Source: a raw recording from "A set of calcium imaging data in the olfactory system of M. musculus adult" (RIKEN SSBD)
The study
Two-photon GCaMP imaging in living adult mice of sensory neuron cell bodies, their axon terminals in olfactory bulb glomeruli, and mitral/tufted cells, comparing activity during nasal airflow and during odors at several dilutions.

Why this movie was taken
It is one trial of an odor series, in narrow strips scanned at about 28 Hz to follow single sniff cycles. The mouse is tracheotomized, with artificial sniffing (one cycle per 0.6 s, inferred). Mitral/tufted cells (dendrites in glomeruli, inferred) express GCaMP3, brighter when calcium rises. Odor: butyric acid 1:100 (inferred from the label), for 12 s. Stimulus times are not recorded; onset is inferred at about 55 s, so the end would be near 67 s. Both panels show the same 334 x 24 µm strip, 0.66 µm per pixel. Top: fluorescence, lightly smoothed. Bottom: dF/F against 48-53 s, blurred: black no change, red/yellow/white increase, blue/cyan decrease. The 282 frames, 0.099 s apart, each average 3 scans and cover 48.0-75.8 s of an 81 s recording. Motion and bleaching are uncorrected; detector offset is not subtracted.

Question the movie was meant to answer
Does mitral/tufted cell calcium change around the odor exposure, and if so where, when and in which direction?

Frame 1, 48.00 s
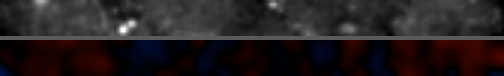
Mitral and tufted cells are the olfactory bulb's output neurons, and they are at rest here, before the odor. Each typically sends its main dendrite into one glomerulus, where axons of sensory neurons expressing the same odorant receptor release glutamate onto it. Depolarization opens voltage-gated calcium channels and NMDA receptors, and GCaMP3 brightens as it binds the calcium. Periglomerular and short-axon cells inhibit these dendrites and the sensory terminals, so a glomerulus can be driven or suppressed. The broad, finely textured patches with darker gaps between them are probably dendritic tufts filling several glomeruli. The few compact bright spots may be tufted cell bodies or thick dendrites, and their brightness alone, which also depends on how much GCaMP3 they hold, does not show that they are active.

Artificial sniffing draws air through the nose about every 0.6 s, and airflow alone can excite some sensory neurons mechanically, so rest need not mean silence. Butyric acid, a short-chain fatty acid, will test which glomeruli respond and in which direction. For now dF/F shows only faint, patchy rises and dips, a little more positive in one broad patch near an end of the strip. Because this frame belongs to the baseline, these probably reflect noise or small sniff-related fluctuations, which one frame cannot separate.

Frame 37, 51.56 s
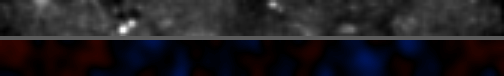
The mitral and tufted cells stay at their pre-odor rest, but rest is not silence: a faint calcium rhythm repeats about every 0.6 s, the sniff cycle. In the broad tuft at one end of the strip, small rises peak near 49.0, 49.6, 50.2 and 51.4 s, the first reaching about 11% and the rest only 2-3%, with dips between. The middle region pulses at a similar spacing, and the tuft at the opposite end does so more weakly. The brightest pair of spots shows no such rhythm, so tissue movement is an unlikely cause.

Each cycle of air probably excites some sensory neurons slightly, mechanically or through traces of odor, and their axons pass this on to the dendrites. In other studies airflow alone evoked responses in sensory axons of about half of all glomeruli (reviewed in PMC13116878). The flicker between rises and dips is therefore partly this rhythm, with photon noise on top.

The dip now strongest between two tufts lies in a dim gap without a clear rhythm, so it is not evidence of inhibition. An odor response would have to exceed these small pulses and stay with particular tufts.

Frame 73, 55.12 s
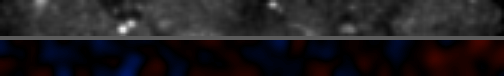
The mitral and tufted cells of one glomerulus answer several sniffs a little more strongly, just before the inferred odor onset. In the broad tuft at the end of the strip farthest from the brightest pair of spots, calcium pulses at 53.2, 53.9 and 54.4 s, by about 11-14%, and more weakly at 55.0 s. Each pulse rises within 0.1-0.3 s, and calcium falls most or all of the way back to rest between them, so this is not one long burst. The spacing matches the sniff cycle, and a pulse of similar kind appeared at 52.0 s. The compact bright structures stay in place, which makes tissue movement a less likely cause.

Airflow is the simplest drive for a rhythm that follows the sniff without odor. In other studies, cells sharing a glomerulus fire in synchrony through external tufted cell bursts, glutamate spillover and gap junctions, which may amplify a weak input here. Why these sniffs work better than earlier ones is not shown.

The opposite tuft swings by up to about 6% in the same period, and the middle region less. Butyric acid has no clear effect yet.

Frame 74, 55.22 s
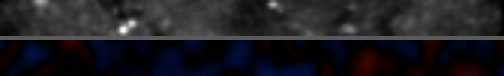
The mitral and tufted cells show no clear odor response in this tenth of a second. The broad tuft that had pulsed more strongly with the last few sniffs is at rest between two sniffs, its small rise near 55.0 s having faded. Elsewhere, small dips and rises swap places, including a dip at the opposite end of the strip where the signal was near zero or slightly positive. The weak dip in the middle region also fits the low phase of its sniff rhythm, and the rest is probably photon noise rather than inhibition.

The strongest rise lies in the dim gap between a compact bright structure and that broad tuft, where few photons make dF/F unreliable; it needs to persist to count. The lack of a response does not yet mean that these glomeruli ignore butyric acid: odor must be drawn in by a sniff, transduced and relayed across a synapse, and its onset time is only inferred.

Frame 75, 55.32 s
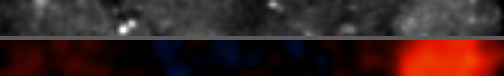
The mitral and tufted cells of one glomerulus now take up calcium together, probably the first response to butyric acid. Within about 0.1 s, the broad tuft that pulsed weakly with earlier sniffs brightens by about a third across nearly its whole visible width. The signal drops off sharply at the dim gap beside it, and the rise spans roughly 65 µm up to the end of the strip, a plausible size for one glomerulus. The compact bright structures do not shift, so movement is an unlikely cause.

Odor-driven sensory axons probably release glutamate onto these dendrites nearly at once, and coupling within the glomerulus may sharpen the synchrony. The earlier sniff pulses also rose quickly but stayed below about 15%, so the size of this jump, more than its speed, suggests a new drive. A stronger airflow response remains possible until the rise continues, since odor onset is only inferred.

The other tufts show only weak changes, although the opposite tuft is about 5% above rest, which could be noise or the start of its own rise. The dim gap is likewise only slightly raised.

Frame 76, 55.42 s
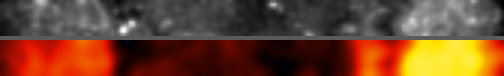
Butyric acid now probably drives mitral and tufted cells of at least two glomeruli. The first tuft keeps gaining calcium, and the broad tuft at the opposite end of the strip, barely above rest a tenth of a second ago, brightens by about 40% across its whole visible width, roughly 75 µm, stopping abruptly beside the brightest pair of spots. Such large rises in distant tufts almost together, far above the weak pulses of earlier sniffs, favor a shared odor input over a local spontaneous burst.

The opposite tuft's rise is smaller, so it emerges from the noise later. Extending both rises back to rest puts its start only about 0.05 s behind the first. Lower receptor affinity, slower recruitment or inhibition could explain the weaker and slightly later response.

The tuft between them rises only weakly, perhaps from out-of-focus light or slight excitation. The pair of spots barely changes, so their brightness is mostly resting fluorescence.

The dim gap beside the first tuft now rises by about 40% too, and curved processes around a dark, cell-sized hole become visible there. It therefore holds responsive dendrites; the hole may be an unlabelled juxtaglomerular cell.

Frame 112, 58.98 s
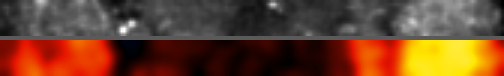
Butyric acid continues to drive the mitral and tufted cells, now visibly once per sniff. Through six sniffs, calcium in both end tufts rises and falls about every 0.6 s without returning to rest, as expected if each breath of odor renews glutamate release before GCaMP3 and the cells have cleared the last. In the first tuft the first two sniffs nearly fuse, peaking near 56.1 s at about +150% or more, the top of the scale. Its peaks then shrink to about 119% by 58.5 s. The opposite tuft peaks near 102% at 56.2 s and then repeats at 87-90%, so it adapts much less. From the second sniff its rises trail those of the first tuft by about 0.1 s. The dim gap beside the first tuft weakens along with it but keeps the later timing, so it may be separate dendrites with their own input.

Sensory adaptation, depression of glutamate release or GABA from periglomerular cells could each weaken successive sniffs.

The part of the middle region nearer the dim gap responds only briefly: it peaks at about 28% at 56.4 s, about 0.2 s after the dim gap, and has mostly faded by 57.2 s. Its neighbors stay active, so stray light from them is not enough to explain this; early excitation cut short by inhibition or rapid adaptation is likely. The rest of the middle region pulses with each sniff by up to about 15%. The opposite tuft keeps a less responsive wedge, which may mark unequally driven dendrites or a glomerular border.

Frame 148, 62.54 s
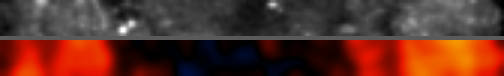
The mitral and tufted cells of the most strongly driven glomerulus are adapting while butyric acid is probably still present. Their tuft still pulses with every sniff, but from about 59.1 to 62.7 s the peaks shrink from 104% to 80% and the troughs from roughly 50% to 40%, so the loss is real and not a matter of sniff phase. Both the side nearer the dim gap and the far side decline. The dendrites in that gap weaken alongside it, from peaks near 71% to 50%. The opposite tuft loses much less, with peaks falling from 85% to about 76%, and keeps its less responsive wedge, so neither uniform bleaching nor a general fall in odor delivery easily explains the decline.

The cause is therefore probably specific to the glomerulus. Its sensory neurons may adapt more under strong drive, their terminals may release less glutamate, or periglomerular inhibition may build up; calcium in the output cells alone cannot separate these. In other studies, repeated sniffs of an odor gave glutamate signals that adapted in some glomeruli but not in others (PMC8059884).

The middle region keeps pulsing weakly with the sniff, near 10% at its peaks and close to baseline in its troughs. The small dips seen at some moments are those troughs, not lateral inhibition.

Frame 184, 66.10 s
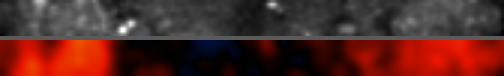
The mitral and tufted cells of the initially stronger glomerulus keep adapting, until their response no longer exceeds that of the other driven glomerulus. Averaged over a sniff, calcium in their tuft falls from about 59% to 47% above rest in these last six sniffs, while the opposite tuft slips only from 55% to 49%. The sniff rhythm continues in both throughout. At this instant the first tuft is lower than its partner because it is in its trough, which it reaches about 0.1 s earlier. The dendrites in the neighboring dim gap fade further, to about 25%.

Since the opposite tuft largely holds its level, an early end of the odor is an unlikely cause. Each glomerulus therefore seems to set its own time course, probably through differences in sensory adaptation, transmitter release or local inhibition, so the relative output of the two changes while butyric acid is probably still present.

In the middle region, the weak dips recur at the low point of each sniff and give way to rises of about 10% between them. This fits a small sniff-linked signal better than lateral inhibition or bleaching.

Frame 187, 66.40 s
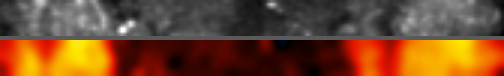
The mitral and tufted cells of both driven glomeruli answer a fresh sniff of butyric acid. The tuft that responded first at onset gains calcium within 0.1 s, peaks near 66.3 s at about 70% and is already easing. The opposite tuft dips slightly, then rises from 66.2 s to about 72% at 66.4 s, its less responsive wedge preserved. A lag of about 0.1 s has recurred on sniff after sniff, so each glomerulus has its own place in the sniff cycle, perhaps set by receptor affinity or local inhibition. In other studies, response latency depended mainly on which glomerulus a cell belonged to (PMC6397951).

The dendrites in the dim gap lag their neighboring tuft by the same 0.1 s and rise in step with the distant one, although their strength has faded more like the neighbor's. They probably have an input of their own, and do not simply share that of the tuft beside them.

This peak is less than half the size of the first ones, so the adaptation of the first tuft holds when peaks are compared with peaks.

The middle region's dips give way to weak rises at the same phase as before, which makes lasting lateral inhibition unlikely.

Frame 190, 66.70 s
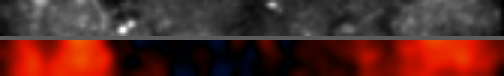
The mitral and tufted cells of both driven glomeruli are losing calcium together, probably as the excitation from one sniff of butyric acid fades before the next. The first tuft falls from its 66.3 s peak of about 70% to 30%, and the opposite tuft from its 66.4 s peak of about 72% to 37%, so both stay well above rest. With less glutamate arriving, the cells pump calcium out and GCaMP3 releases it, over a few hundred milliseconds that leave part of the response in place. The fall has the same shape and timing as after earlier sniffs, although odor removal could begin the same way, and only a new rise would separate them.

The dendrites in the dim gap fall with the same late timing as the opposite tuft.

The middle region slips from weak rises to scattered dips, as it had one sniff earlier, at 66.1 s. This is its regular small sniff-linked swing, from weak input, out-of-focus light or inhibition. The bright pair of spots holds its position, so movement is an unlikely cause.

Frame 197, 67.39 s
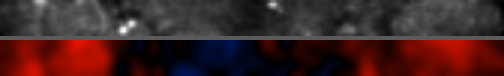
The mitral and tufted cells of both driven glomeruli answer one more sniff of butyric acid, then lose calcium further than after the last one. The first-responding tuft jumps at 66.8 s and peaks near 66.9 s; the opposite tuft dips slightly, then follows about 0.1 s later, peaking near 67.0 s. This repeats the previous rise about 0.6 s on, as sniff-locked drive with a glomerulus-specific latency predicts. The two tufts now reach about the same peak, near 68% above rest, which is far less than the first tuft's early responses.

By 67.4 s both tufts are below their last trough, and the first-responding tuft keeps falling when its next rise was due. Odor may therefore be ending, as the inferred time suggests, although a delayed or weaker sniff response remains possible.

The middle region swings from weak rises to a broader dip as the drive fades, consistent with a small sniff-linked signal over bleaching or inhibition.

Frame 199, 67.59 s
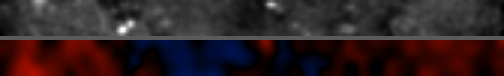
The mitral and tufted cells of both driven glomeruli have probably lost their butyric acid drive, because the sniff response due near 67.4 s does not appear. The first-responding tuft falls steadily from 16% to 7% above rest in these 0.2 s, and the dendrites in the dim gap from 11% to 3%. Every sniff for the last 12 s brought a rise, so this gap fits odor removal near 67 s; a delayed sniff remains possible until another cycle passes. The remaining signal is probably calcium still being cleared, plus slow GCaMP3 unbinding.

The opposite tuft does not decay evenly: its zone beside the bright pair falls steadily from 23% to 10%, whereas the zone farther out falls less, from 19% to 14%. Those zones may belong to separate glomeruli or to dendrites with different drive or calcium clearance.

The middle region's dip persists instead of swinging back up, as expected if the sniff input is missing. Bleaching or weak inhibition could explain why it lies below baseline.

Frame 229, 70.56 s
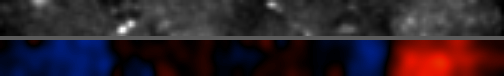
The mitral and tufted cells lose their butyric acid response, and then one glomerulus alone becomes active again, sniff by sniff. Both driven tufts are near rest by 68.1 s, apart from a narrow outer zone of the opposite tuft that fades by 68.6 s, which supports odor removal. From 68.3 s the first-responding tuft pulses about every 0.6 s, and the pulses grow from about 6% to 8, 13, 19 and 30%, the last just being reached now.

These pulses resemble the pre-odor ones but soon exceed them. They come about 0.1 s later in the sniff cycle than the odor-driven rises, as the pre-odor pulses did, which favors airflow over leftover odor, although weak odor could also act late. Growth from sniff to sniff suggests that the tuft's sensitivity is recovering or rising, for example as sensory adaptation or periglomerular inhibition eases.

The opposite tuft and the dim gap instead settle about 11% below baseline, and the opposite tuft shows no clear sniff pulses. This drop came within about 2 s of the odor's end, whereas seven seconds of imaging before odor brought no comparable fall, and the bright pair of spots barely dims. Suppression is therefore more likely than bleaching. The dendrites may have lost the weak sensory drive they had at rest, or be inhibited. The middle region still swings weakly with the sniff.

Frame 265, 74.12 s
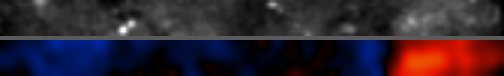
The mitral and tufted cells of the first-responding glomerulus stay active alone, with one calcium pulse per sniff, long after the inferred end of odor. Peaks grow to about 41% by 71.8 s and then hold at 32-44%, while troughs climb from about 7% to 16%. Averaged over a sniff, calcium rises from about 17% to 27-29% and levels off by 73-74 s. The frame now is on the rising side of a pulse.

The rhythm shows that each sniff renews the input, so steady excitation within the glomerulus cannot explain it alone. The pulses keep the late timing of the pre-odor ones, about 0.1 s after the phase of the odor-driven rises. Airflow acting on a glomerulus whose inhibition has eased, or whose sensory neurons have become more excitable, fits this; traces of odor reaching a sensitive glomerulus remain possible, although a response that grows after the odor's end fits poorly with odor simply washing out.

The opposite tuft and the dim gap remain about 11% below baseline without drifting further. Continued bleaching should keep lowering them, so this favors lasting suppression. The middle region's weak rises and dips are again its small swing with each sniff.

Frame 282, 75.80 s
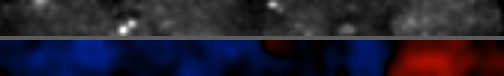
The mitral and tufted cells of the first-responding glomerulus are still active in time with the sniffs, about 8 s after the inferred end of odor. Calcium peaks across their tuft near 74.8 s, drops by 75.2 s, peaks again at 75.4 s and drops by 75.8 s, a spacing that matches the 0.6 s cycle. The compact bright structures hold still, so tissue movement is an unlikely cause. Input is therefore renewed by each sniff, probably from airflow and less likely from traces of odor. Bursting external tufted cells, which can lock to sniffing in other studies, may amplify it. The pulses are about three times larger than before the odor, perhaps because inhibition has eased.

The peaks of about 41% and 38% and troughs near 13% are close to those of the preceding few sniffs, so the activity has reached a plateau; any waning is slight.

The middle region swings weakly in step. The opposite tuft and dim gap stay about 11% below baseline and level, and the opposite tuft has lost the faint sniff rhythm it showed before odor. This favors suppression, or loss of its resting drive, over bleaching.

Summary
Mitral and tufted cells carry the olfactory bulb's output. Sensory axons excite their dendrites within glomeruli, local interneurons inhibit them, and GCaMP3 reports the resulting calcium. Before odor, calcium already swung faintly with the 0.6 s sniff cycle, most in one end tuft, where pulses reached 11-14%. At 55.3 s calcium jumped across that tuft and almost at once, about 0.05 s later, in the tuft at the opposite end, probably as butyric acid arrived. For 12 s both rose and fell with every sniff, the first tuft leading by about 0.1 s. The first tuft adapted strongly, from peaks near 150% or more to about 70%; the opposite one fell only from about 100% to 70%, so their outputs converged. Part of the middle region answered only the first two or three sniffs. The rise due near 67.4 s failed, and both tufts were near rest by about 68.1-68.6 s. From 68.3 s the first tuft pulsed again alone with each sniff, growing to about 40%, while its partner settled below baseline.

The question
The movie answers this well for one trial. Calcium increases in the two end tufts, probably separate glomeruli, and in the dim gap from 55.3-55.4 s until about 67.4 s, locked to the sniff; the frames at 55.32, 66.40 and 67.39 s show the jump, a sniff response and its fading. The middle region swings by about 10-15% with each sniff, and its side nearer the dim gap adds a brief rise to about 28% at 56.4 s. After odor, the first tuft increases again, whereas the opposite tuft and the dim gap fall to about 11% below baseline (75.80 s). That fall develops at the odor's end and then stays level while the bright pair barely dims, so suppression is more likely than bleaching. Three repeat trials show the same pattern, including one whose responses began about 0.7 s later. Attributing the increases to butyric acid is therefore likely, but stimulus times are inferred and there is no air-only trial.

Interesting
1. The first tuft resumes sniff-locked activity alone from 68.3 s, with pulses about three times larger than before odor. They come about 0.1 s later in the sniff cycle than the odor responses, as the pre-odor pulses did, which suggests airflow acting on a more excitable glomerulus rather than leftover odor. I am confident of the activity and its timing, less so of the cause. Clean air, paused sniffing or glutamate-receptor block would help separate these.

2. The first tuft leads its partner by about 0.1 s on nearly every sniff after the first, in all four trials. Receptor affinity or local inhibition could set this latency, making timing a possible odor signal; glomerulus-specific latencies are known in other cells of the bulb (PMC6397951). I am fairly sure of the lag. Imaging of the sensory terminals and other dilutions could test where it arises.

3. The opposite tuft ends below its own baseline and loses the faint sniff rhythm it had before odor. It may have lost resting sensory drive through adaptation, or be inhibited; in other work, suppressed mitral and tufted cells usually received less glutamate (PMC8059884). The dip is secure, the cause a guess. Imaging glutamate on the same dendrites could decide.

